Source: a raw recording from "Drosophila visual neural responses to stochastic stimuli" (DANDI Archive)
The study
The authors image neurons of the motion-detection circuit in the optic lobe of living fruit flies during visual stimulation. They alter ion channel expression in single cell types to ask how input timing relates to the speed tuning of motion detection. The direction-selective T4 cells (light edges) receive excitation from Mi1 and Tm3 and inhibition from Mi4 and CT1.

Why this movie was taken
It is one of many recordings in the collection, a control female with no manipulation listed (Mi1_GC6f); other flies carry RNAi in Mi1. Mi1 neurons express GCaMP6f (brighter when calcium rises), imaged by two-photon at 930 nm. One grey fluorescence panel. The clip is an arbitrary excerpt (raw frames 8217-8996 of 10105), 0 to 59.69 s, 195 frames, each averaging 4 raw frames (about 0.31 s per frame, assuming the stated 13 Hz; the series header says 3 Hz, taken to be an error). Light smoothing, one fixed contrast, 2x enlargement; scale not recorded. The stimulus and its timing in this clip are not stored. Horizontal stripes or uniform flicker are probably stray stimulus light; black margins and jumps can come from earlier motion correction. The view may be rotated or mirrored. The clip was not chosen for its content and may be uneventful.

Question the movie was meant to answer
How does calcium in control Mi1 neurons vary over time during a visual stimulus session, if at all, and where in the field?

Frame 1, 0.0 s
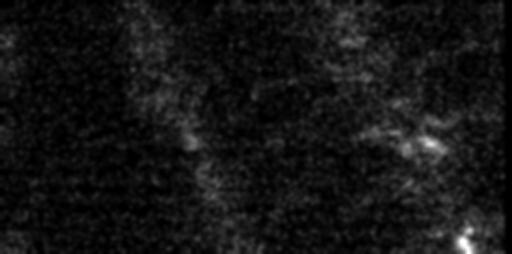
Mi1 is a columnar medulla interneuron, repeated about once per visual column, so its population forms a retinotopic map. From other work, each cell has its body in the medulla cortex and a neurite running down the column, with dendrites in layers M1 and M5 and outputs in M9/10 [PMC6845231, PMC7655108]. L1 releases glutamate in the dark, which inhibits Mi1 partly through glutamate-gated chloride channels. Light reduces that release and Mi1 depolarizes; its light response survives loss of this channel in Mi1 alone, so parallel routes must help [PMC6845231]. Calcium then enters through voltage-gated channels, and Mi1's cholinergic terminals excite T4 in M10. How long this calcium signal lasts helps set the timing T4 compares with its other inputs. This control fly shows Mi1 with its channels unaltered, and GCaMP6f reports how calcium rises and falls during the stimulus.

At the start, Mi1 arbors occupy two roughly parallel bands, probably two medulla layers cut obliquely, separated by a darker zone where a faint thread may be a connecting neurite. A faint rounded structure beyond the diffuse band could be a cell body; if so, the diffuse band is probably M1 and the patchy one M5. GCaMP6f signal is low in the diffuse band and stronger in a few patches along the other, brightest at the field's lower edge. Those patches could be arbors with raised calcium, or simply denser arbors or higher indicator expression. One frame cannot separate these; only change over time can, and the stimulus phase is unknown.

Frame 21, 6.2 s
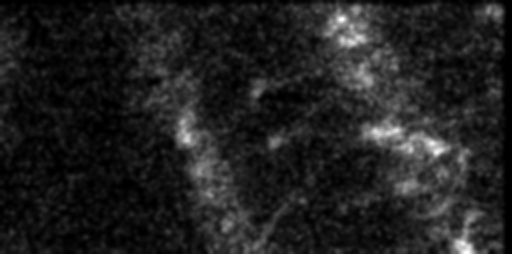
Calcium in the Mi1 population probably falls first, then rises in stages that end in a joint rise of both layers. From 0.9 to 1.8 s GCaMP6f drops by about half in the lower-edge spot and in the outer part of a small cluster midway along the patchy band. The upper patch then roughly doubles by 3.1 s and stays fairly bright to 4.9 s. After a dip at 5.2–5.5 s, both bands and the thin processes between them strengthen, and at 6.2 s one spot in the diffuse band doubles within a third of a second. A joint rise fits Mi1 anatomy: one cell has arbors in several layers, so depolarization, perhaps as light relieves L1's glutamatergic inhibition, would raise calcium throughout it.

The arbors keep much the same layout across the final jump, which favours calcium. It is not clean evidence, though: a curved fibre comes into view and the tissue shifts slightly, so brain movement may have brought more arbors into focus. The lower-edge spot falls, partly recovers by 4.9 s and dips again, on a different course from the upper patch. Fixed expression alone cannot explain the pattern; local calcium or focus must also contribute.

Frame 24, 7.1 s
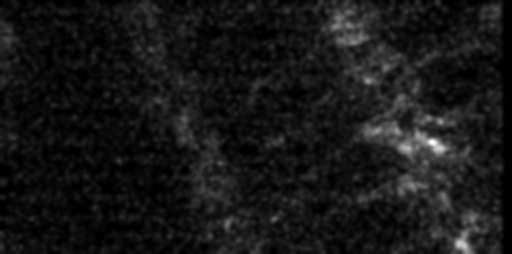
Mi1 calcium probably falls back across most of the population within about a second of the 6.2 s peak. GCaMP6f fades step by step in the diffuse band, in the upper patch of the patchy band and in the thin processes between them. That pace suits calcium being pumped out and buffered after its entry slows, plus the indicator's own decay (a few hundred milliseconds in other neurons). Renewed L1 inhibition or a waning light response could both close the calcium channels; the unknown stimulus leaves this open.

The decline is uneven: the midway cluster keeps a bright outer spot to 7.1 s while its neighbours dim. It may belong to columns still being driven, or to densely labelled arbors with a high resting signal. Focus is also still shifting, since the curved fibre is lost by 7.1 s while another thin process emerges beyond the patchy band from 6.8 s, so part of the fading may be arbors leaving the plane.

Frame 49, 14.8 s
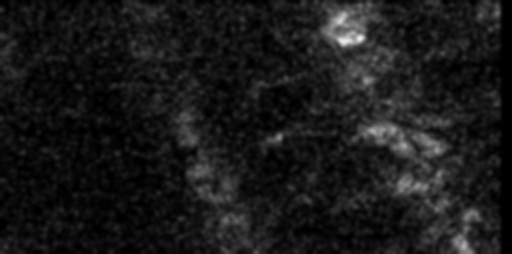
Mi1 calcium probably stays modest for several seconds, with one partial rebound, then rises again in some columns more than others. The midway cluster's bright outer spot fades by 8.0 s, returns at 9.5–10.2 s, and is gone by 11.7 s. A spot in the diffuse, opposite layer and the lower-edge spot are also brighter around 9.5–10 s. This weakens the idea that the outer spot was just a dense arbor with a high resting signal. GCaMP6f in the cluster is weakest near 11.7 s. The upper patch, lowest at 9.2 s, climbs from about 12 s to a brief peak at 13.8 s, when the cluster and a small swelling between the bands also brighten. It is nearly as bright at 14.8 s. The arbors thus do not rise as one. Columns viewing different points could be driven at different times, but the stimulus is unknown.

Focus is a rival explanation: processes beyond the patchy band appear with the 10.2 s rebound, and by 14.8 s the swelling and thin neurites between the bands are sharp instead. One neurite runs from the swelling toward the midway cluster, supporting the view that Mi1 fibres link the layers. Mi1 light responses can last well under a second, so this slow trend may hide briefer ones.

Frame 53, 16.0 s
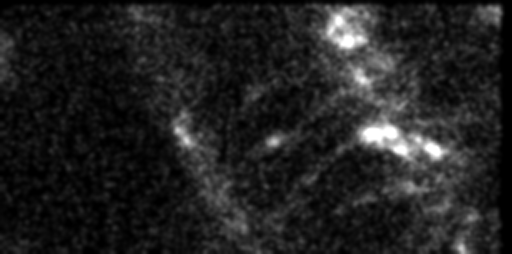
Mi1 calcium probably jumps in a subset of columns within about a third of a second. GCaMP6f dips slightly by 15.1 s and recovers through 15.7 s. At 16.0 s the midway cluster nearly doubles, as do the small swelling and the arbors just below the upper patch, while the upper patch and one spot in the opposite layer rise by about half. Fast calcium entry through voltage-gated channels as these cells depolarize would fit this speed. Arbors beyond the midway cluster, toward the lower edge, do not share the surge, so it is not a uniform gain in brightness; local visual drive could explain that.

Motion remains a rival: the tissue shifts slightly with the jump, as at 6.2 s. The cluster keeps its place and rough outline, which favours calcium without proving it. A neurite from this cluster toward the opposite layer, faint by 15.7 s, is now clearer. A further thin process heads for the arbors below the upper patch, so several separate fibres probably cross between the layers here.

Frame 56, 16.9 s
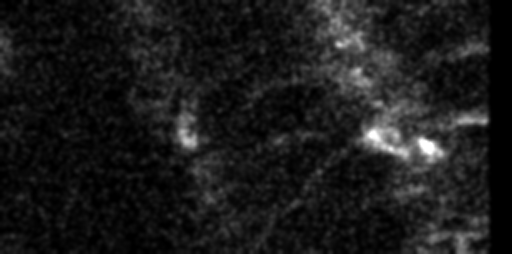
Mi1 calcium probably stays high in the midway cluster for about 0.6 s, then falls while other columns are already fading. The cluster remains brightest through 16.6 s, its core above the display ceiling so that its true peak is hidden, and drops by 16.9 s, leaving one strong spot and a ring-like outline. The upper patch and the small swelling dim earlier, in steps from 16.3 s. Continued drive to the cluster's columns could explain this lag, with the fall reflecting reduced calcium entry, clearance and indicator decay.

The last step is doubtful as pure calcium decline. Processes beyond the patchy band emerge from 16.3 s and brighten as the cluster dims, while the dark margin widens, so the plane is probably moving. The spot in the opposite layer fades only modestly.

The neurite from the cluster is clearer at 16.3–16.6 s, then thin but traceable, supporting a real link between layers. If the faint rounded structure beyond the opposite layer is a cell body, the outer processes run away from the cell bodies and are probably Mi1 axons going on from M5 toward M9/10.

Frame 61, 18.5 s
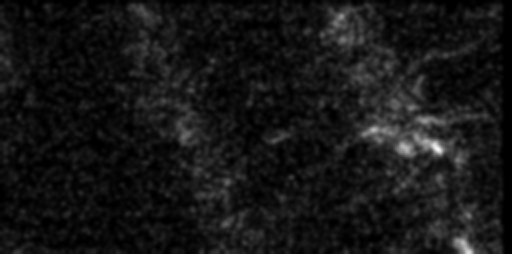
Mi1 calcium probably continues to fall from the 16 s surge, unevenly and with one partial rebound. The ring-like part of the midway cluster and the strong spot in the opposite layer both dim by 17.2 s, as expected if calcium entry has slackened and clearance and indicator decay take over. The cluster's outer spot stays bright longer, then weakens by 18.5 s, so its arbors do not decay together.

The cluster's brief gain at 17.5–17.8 s is poor evidence of renewed drive: its ring gives way to separate bead-like varicosities, which suggests the plane now crosses different arbors. The lower-edge spot returns from 17.2 s as the dark margin narrows, so tissue shift could explain it without a calcium rise.

By 18.2 s an outer process curves in toward the patchy band, and another reaches the cluster. The only rounded, body-like structures lie faintly on the other side, beyond the opposite layer. That arrangement suggests the opposite layer is M1, the patchy band M5, and these outer processes axons bound for M9/10, where Mi1 contacts T4.

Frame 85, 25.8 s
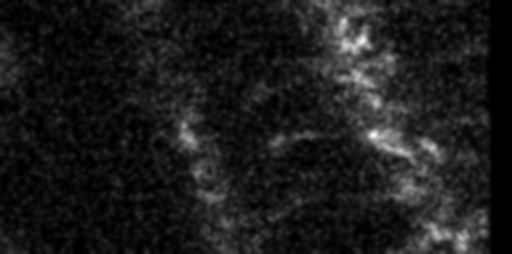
Mi1 calcium probably falls to a low level, then climbs over several seconds, first in the upper patch and then in both layers. GCaMP6f is weakest near 20.3 s. The lower-edge spot flares at 20.6–20.9 s, with smaller gains in the cluster and upper patch, and has faded by 21.5 s. The upper patch strengthens by 23.4 s. At 24.3 s the midway cluster and the matching spot in the opposite layer brighten together; they sag by 25.5 s and recover by 25.8 s, when much of the patchy band is bright. Repeated or sustained drive could build such a rise, but the stimulus is unknown.

The dark margin is similarly wide at 19.7 and 23.4 s, yet brightness differs, and the upper patch stays bright as the margin narrows at 24.6 s. Sideways shift alone therefore cannot explain the rise, although the sharper arbors suggest depth also changed.

By 25.8 s the swelling's neurite clearly arches toward the midway cluster. A second fibre runs between the layers nearer the lower edge, as expected for separate columns.

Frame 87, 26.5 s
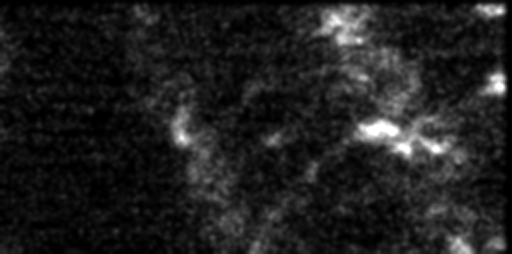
Mi1 calcium probably jumps in both layers at 26.2 s, but movement of the brain through the imaging plane accounts for part of what follows. In a third of a second GCaMP6f rises by about half in the upper patch, the midway cluster and the spot in the opposite layer alike, as shared depolarization would produce. By 26.5 s the cluster is slightly brighter still and breaks into intense, separate patches, while the upper patch already eases and the spot holds. Arbors between the cluster and the lower edge fade through the jump. Local visual drive could produce that contrast, but so could crossing denser arbors: the cluster's shape changes, and the tissue shifts as one dark margin narrows.

Two bright structures now lie beyond the patchy band, one of them faint at 26.2 s. If the patchy band is M5, they are probably axons or the edge of the M9/10 arbors. A faint fork from the cluster reaches outward, hinting at continuity.

The cluster's own neurite now slants past the swelling toward the opposite layer, so the swelling's link to this cluster remains unsettled.

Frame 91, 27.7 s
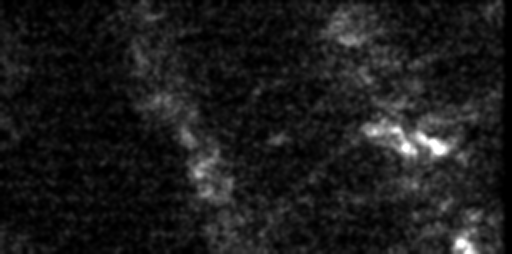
Mi1 calcium probably eases in the inner part of the midway cluster while its outer part stays high. GCaMP6f there drops from a solid bright patch at 26.5 s to separate beads by 27.1 s, yet the outer varicosities stay bright to 27.7 s. Slackening calcium entry with clearance could explain the inner decline, and the upper patch fades over the same second.

Depth shift probably contributes. The two structures beyond the patchy band nearly vanish in place by 26.8 s, just as a neurite sharpens from the cluster to the opposite layer, then fades. In that layer the bright spot weakens while neighbouring arbors toward the lower edge strengthen by 27.7 s, so decline is not population-wide; new drive or a new plane could explain the gain.

At 26.8 s the swelling lies clearly off the cluster's neurite and has its own short process, so it probably belongs to another fibre. Thin processes run outward from the cluster at 27.1–27.4 s, supporting continuity beyond the patchy band.

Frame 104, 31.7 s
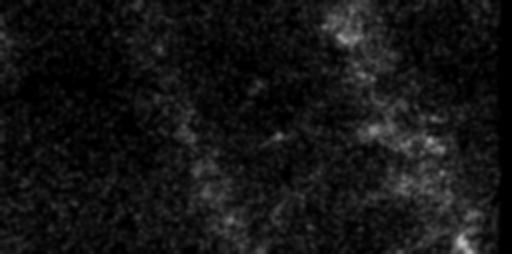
Mi1 calcium probably winds down over about four seconds in the midway cluster and the opposite layer, with one rebound shared by both, while the upper patch recovers only late. In the cluster, GCaMP6f narrows to one intense outer spot at 28.3 s and drops by 28.9 s. It partly rebounds as two spots at 29.5 s, then fades to weak beads by 31.7 s. The arbors in the opposite layer dim after 28.3 s, brighten with the cluster at 29.5 s, and fade again. Loss of drive, with calcium entry falling below clearance, would explain the overall decline. The upper patch stays weak until about 30.8 s and strengthens at 31.1–31.4 s, and the lower-edge spot is strongest at 28.3–29.5 s, so these columns do not share one time course. Retinotopic drive could stagger them, though the stimulus is unknown.

Because two separate layers take part, the 29.5 s rebound could be renewed calcium entry. Bright structures beyond the patchy band reappear with it, however, and are nearly gone by 30.5 s, so depth probably shifted too. At 31.7 s the swelling and its short process are sharp although both layers are dim, so general blur alone cannot explain the low signal.

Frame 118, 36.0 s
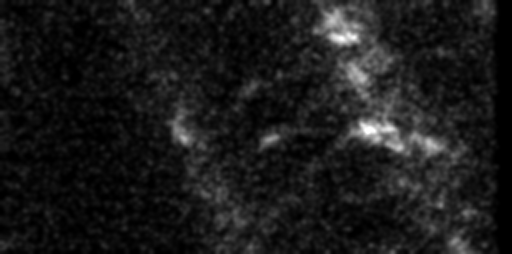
Mi1 calcium probably stays low to modest for about four seconds, then jumps again in selected columns of both layers. GCaMP6f recovers a little in the midway cluster at 32.3–32.9 s and is weakest there near 34.2 s. The upper patch rises to 32.9 s, falls back by 34.2 s and climbs again to 35.4 s, so it leads the cluster. By 36.0 s the cluster nearly doubles together with the swelling and one spot in the opposite layer, and the upper patch rises by a third; arbors toward the lower edge do not join. Depolarization opening voltage-gated calcium channels would fit this speed, and largely the same set rose at 16.0 s.

The larger rises now fall near 6, 16, 26 and 36 s. This roughly ten-second spacing suggests a repeating stimulus, but stimulus-linked or rhythmic brain movement could also produce it. The dark margin widens again at 36.0 s, yet it was at least as wide at 32.3 s with the cluster dim, so sideways shift alone is insufficient; depth remains possible.

A faint thread now joins the swelling to the cluster, so my 27.7 s conclusion that it belongs to another fibre looks doubtful.

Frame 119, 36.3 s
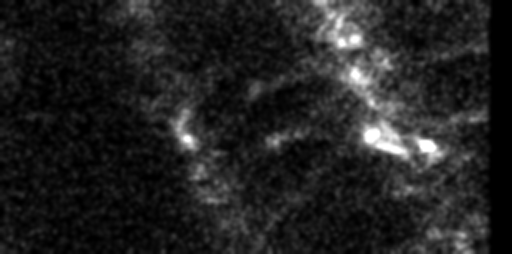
Mi1 calcium probably keeps rising for another third of a second in the columns that jumped at 36.0 s, now also in the cluster's outer varicosity and the arbors just below the upper patch. GCaMP6f strengthens by about half in the midway cluster and in the matching spot of the opposite layer, and the swelling holds its brightness. Continued calcium entry during depolarization, plus the indicator's own rise time, would fit; arbors toward the lower edge still join little.

Movement again accounts for part of this. The upper patch resolves into two compact beads and the cluster into a bright bead and a bar, so different or sharper arbors are in the plane. Two thin processes appear beyond the patchy band, but similar ones emerged as the cluster dimmed at 16.9 s, so their appearance does not by itself predict brightness.

The thread from the swelling toward the cluster is no longer continuous, so that link remains unsettled.

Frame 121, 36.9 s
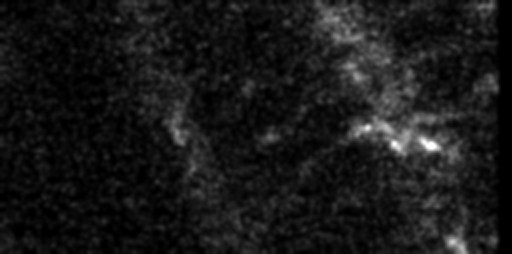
Mi1 calcium probably starts falling in both layers within a third of a second of the 36.3 s peak. GCaMP6f drops at 36.6 s in the upper patch, the midway cluster and the opposite layer's spot, and further by 36.9 s. Reduced calcium entry, clearance and indicator decay could produce this pace. The cluster's outer varicosity again outlasts its inner arbors, as after the 16 and 26 s rises. Longer drive, slower clearance or denser labelling there could explain this, but so could a repeated movement of the brain.

Movement clearly contributes: the cluster's bead and bar give way to a mottled patch, then a thin arch with separate spots, so the plane is crossing different arbors. The lower-edge spot strengthens as the dark margin narrows, making its gain weak evidence of calcium entry.

By 36.9 s a faint neurite leaves the cluster toward the opposite layer, passing clear of the swelling, which again favours separate fibres.

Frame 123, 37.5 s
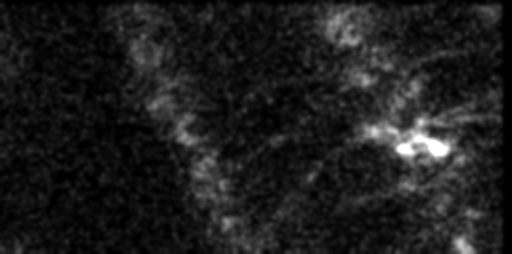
Calcium in Mi1 probably rises again, so the fall at 36.9 s was only a brief dip, at least in the midway cluster. There GCaMP6f strengthens in the outer varicosity and a neighbouring inner spot by 37.2 s, and by 37.5 s they are intense and joined by an arch, while the upper patch stays low. Renewed depolarization and calcium entry would fit. The cluster also partly rebounded at 17.5–17.8 s and 29.5 s, one to three seconds after earlier rises, so a second phase may recur, though repeated brain movement could too.

Depth has clearly changed as well. The opposite layer now resolves into a row of separate clumps, probably arbors of successive columns, and several thin processes sharpen beyond the patchy band. The lower-edge spot barely gains, so brightening is not uniform.

The cluster's neurite now carries a small bead toward the opposite layer, while the swelling has become part of a second, roughly parallel fibre. This strengthens the case for separate columns.

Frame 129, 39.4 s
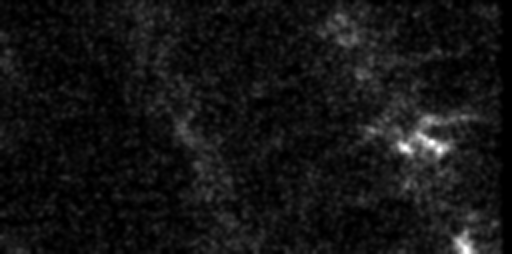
Mi1 calcium probably stays high in the midway cluster for about a second, then falls in both layers. GCaMP6f stays intense there through 38.5 s, with the cluster's inner beads peaking near 37.8 s. The opposite layer holds up until 38.5 s, then dims sharply by 39.1 s, to about half, and the cluster weakens further by 39.4 s. Sustained drive followed by reduced calcium entry, clearance and indicator decay would fit.

This fall is better evidence of calcium than the earlier ones: the dark margin stays steady, and the cluster keeps its two bright bodies and outer process, in place, as they dim. The lower-edge spot peaks with the cluster at 38.5 s and also declines, though less, so the loss is widespread but not uniform. The blurring of the opposite layer and loss of fine fibres still allow some depth shift.

At 37.8 s a neurite runs from the cluster's inner beads almost to the opposite layer, while outer processes join the cluster from beyond. This is the clearest support yet for Mi1 fibres passing through the patchy band, although which belong to one cell is unresolved.

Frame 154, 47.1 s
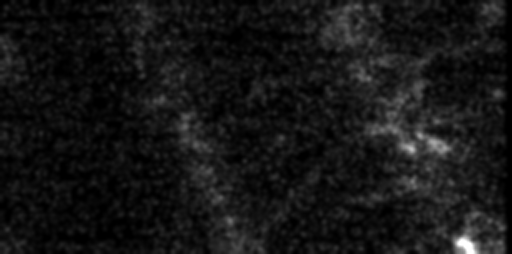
Mi1 calcium probably settles to a low level in the midway cluster by about 41 s, then goes through a weak rise whose arbors peak in turn. In the cluster, GCaMP6f shrinks to one outer spot at 40.6 s and is lowest near 41.2 s, as expected when clearance outpaces entry. The upper patch strengthens at 41.8–43.1 s, so its columns again follow another time course. At 45.8–46.2 s the upper patch, the cluster's inner arbors and the swelling brighten together. At 46.5–46.8 s the cluster's outer bodies follow and the lower-edge spot reaches its peak. This inner-then-outer order and the roughly ten-second spacing match the earlier rises. The cluster reaches only about half its 36–38 s level, though, and the spot in the opposite layer hardly joins, so support for a repeating stimulus is only partial.

By 47.1 s the outer bodies are already fading, in much the layout they had at 39.4 s but dimmer. Lower calcium could explain that, although their outer process is weak, so the plane is not identical. The lower-edge spot stays intense while the upper patch fades; local drive or tissue shift could produce this contrast.

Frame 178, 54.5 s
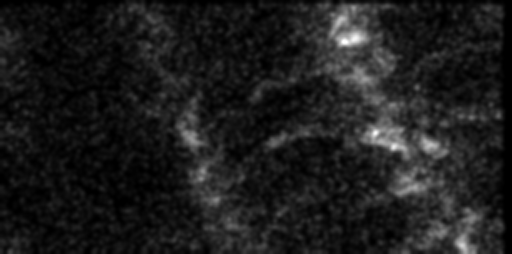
Mi1 calcium probably sinks to a low level across both layers by 50.8 s, then climbs over nearly four seconds. After a small gain in the midway cluster at 49.5 s, GCaMP6f turns dim and diffuse. From 52.0 s it strengthens in the upper patch and the cluster, then in the opposite layer by 53.2 s, and by 54.5 s most of the patchy band is bright. Sustained or repeated drive could build this ramp, as in the climb to 25.8 s. The lower-edge spot drops after 48.3 s and never regains that level.

Depth shift probably contributes, since fibres sharpen as the arbors brighten. Still, the cluster holds much the same layout from 52.0 to 54.5 s while it intensifies, which favours some calcium entry.

Two parallel fibres now each bear a swelling: one arches to the cluster, the other toward the arbors below the upper patch. My conflicting notes on "the swelling" may therefore have mixed two fibres, probably from separate columns.

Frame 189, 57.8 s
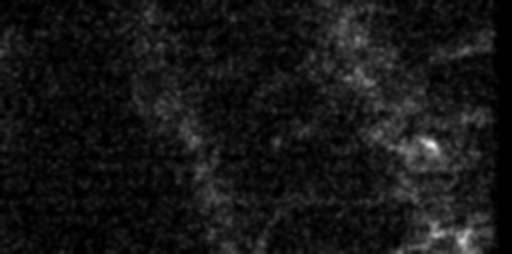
Mi1 calcium probably jumps within a third of a second in both layers, on top of the earlier climb, then falls unevenly. After a dip at 55.1 s and recovery by 55.7 s, GCaMP6f rises at 56.0 s. The spot in the opposite layer nearly doubles and the midway cluster gains about a third. The upper patch and the arbors below it, already bright, gain less. The cluster keeps its layout and the dark margin stays steady, so this is among the better evidence for calcium entry through voltage-gated channels.

By 56.6 s most of these arbors dim, as expected if entry slackens and clearance and indicator decay take over. The outer varicosity instead peaks near 56.9 s, after the inner arbors, as in earlier rises. Processes beyond the patchy band sharpen as the margin widens, so a depth shift may contribute.

The rise restores the roughly ten-second spacing after the weak one near 46 s. The dip, jump and later shift resemble those at 15–17 s, so a repeating stimulus and recurrent movement both remain possible.

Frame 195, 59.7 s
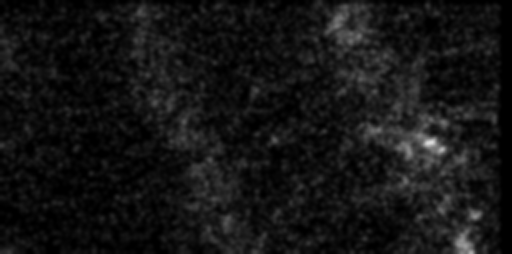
Mi1 calcium probably goes through a second high phase about two to three seconds after the 56.0 s jump, then falls. GCaMP6f strengthens in the midway cluster at 58.2 s, eases slightly, then peaks at 59.1 s in both layers and along an outer process reaching the cluster. Renewed depolarization would raise calcium throughout each cell in this way. Most arbors dim by 59.4 s and further by 59.7 s, as expected when clearance and indicator decay outpace calcium entry.

The 58.2 s gain is ambiguous, because the dark margin narrows and the cluster becomes two bodies. The 59.1 s peak and fall are better evidence for calcium, since layout and margin stay nearly steady, though small depth shifts remain possible.

The high phase and fall repeat those at 37–39 s with nearly the same delay after the jump. Control Mi1 calcium thus probably fluctuates roughly every ten seconds, most clearly in the midway cluster, but recurrent movement could mimic part of this rhythm.

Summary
Mi1 neurons repeat about once per visual column. From other work, light lifts L1's glutamatergic inhibition (parallel routes also contribute, PMC6845231), Mi1 depolarizes, calcium enters, and Mi1 excites T4 in M10. Here GCaMP6f labels Mi1 arbors in two layers, crossed between by thin, bead-bearing neurites. Faint cell bodies lie beyond the opposite layer. That layer is therefore probably M1 and the patchy band M5, both dendritic layers, with the outputs to T4 mostly outside the field.

Calcium probably fluctuated throughout, though the tissue also moved through the plane. Large rises came at about 6, 16, 26, 36 and 56 s, with a weaker one near 46 s. Their order was similar. The upper patch usually brightened over several seconds beforehand. Then the cluster's inner arbors, the swelling and a spot in the opposite layer jumped in well under a second (16.0, 26.2, 36.0, 56.0 s). The cluster's outer varicosity peaked 0.6 to 3 s after the first jump (16.6, 27.7, 38.5, 59.1 s), often with the rest of the opposite layer. Signal then sank to dim levels (20.3, 34.2, 41.2, 50.8 s), as expected when clearance outpaces entry. The rise near 46 s kept only part of this order.

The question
The movie answers this partly. Control Mi1 signal clearly varies over time and place: the midway cluster and the spot in the opposite layer each change about three- to fourfold between troughs and peaks, and the upper patch follows another course. The best evidence that calcium contributes is the joint change of two separate layers while layout and margin stayed nearly steady: the 38.5–39.4 s fall, the 56.0 s jump and the 59.1–59.7 s peak and fall. Elsewhere, as at 16.9 s, different arbors and a wide margin point to movement. The brightest peaks exceed the display ceiling, so the size of the calcium change is uncertain. Without stimulus times, neither visual drive nor the control's response timing can be established, and averaging may hide faster responses.

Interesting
First, the rises recur about every ten seconds. Sideways movement does not share this spacing and is nearly unrelated to brightness, but movement in depth is not excluded. Two other control recordings lack the rhythm; one instead shows brief, population-wide flashes of signal about every four seconds. The rhythm is therefore not a constant feature of Mi1, and a repeating stimulus in this session is a likely cause. I am fairly sure of the spacing and unsure of the cause. Recovering stimulus times, recording in darkness and adding a calcium-insensitive red marker would decide.

Second, the cluster's outer varicosity peaks later than its inner arbors after each jump. It may belong to a neighbouring column reached later by a moving stimulus, clear calcium more slowly, or enter the plane later, since outer processes sharpen at the same time. My confidence in the order is moderate, in the cause low. Sparse labelling with fast volumetric imaging would test it.

Third, the upper patch ramps up before the jumps and then falls while the outer varicosity is still rising, and the lower-edge spot often peaks last. Columns along the retinotopic map might see successive stimulus phases, or the tissue might tilt. My confidence is low. Mapping receptive fields in motion-corrected volumes would decide.

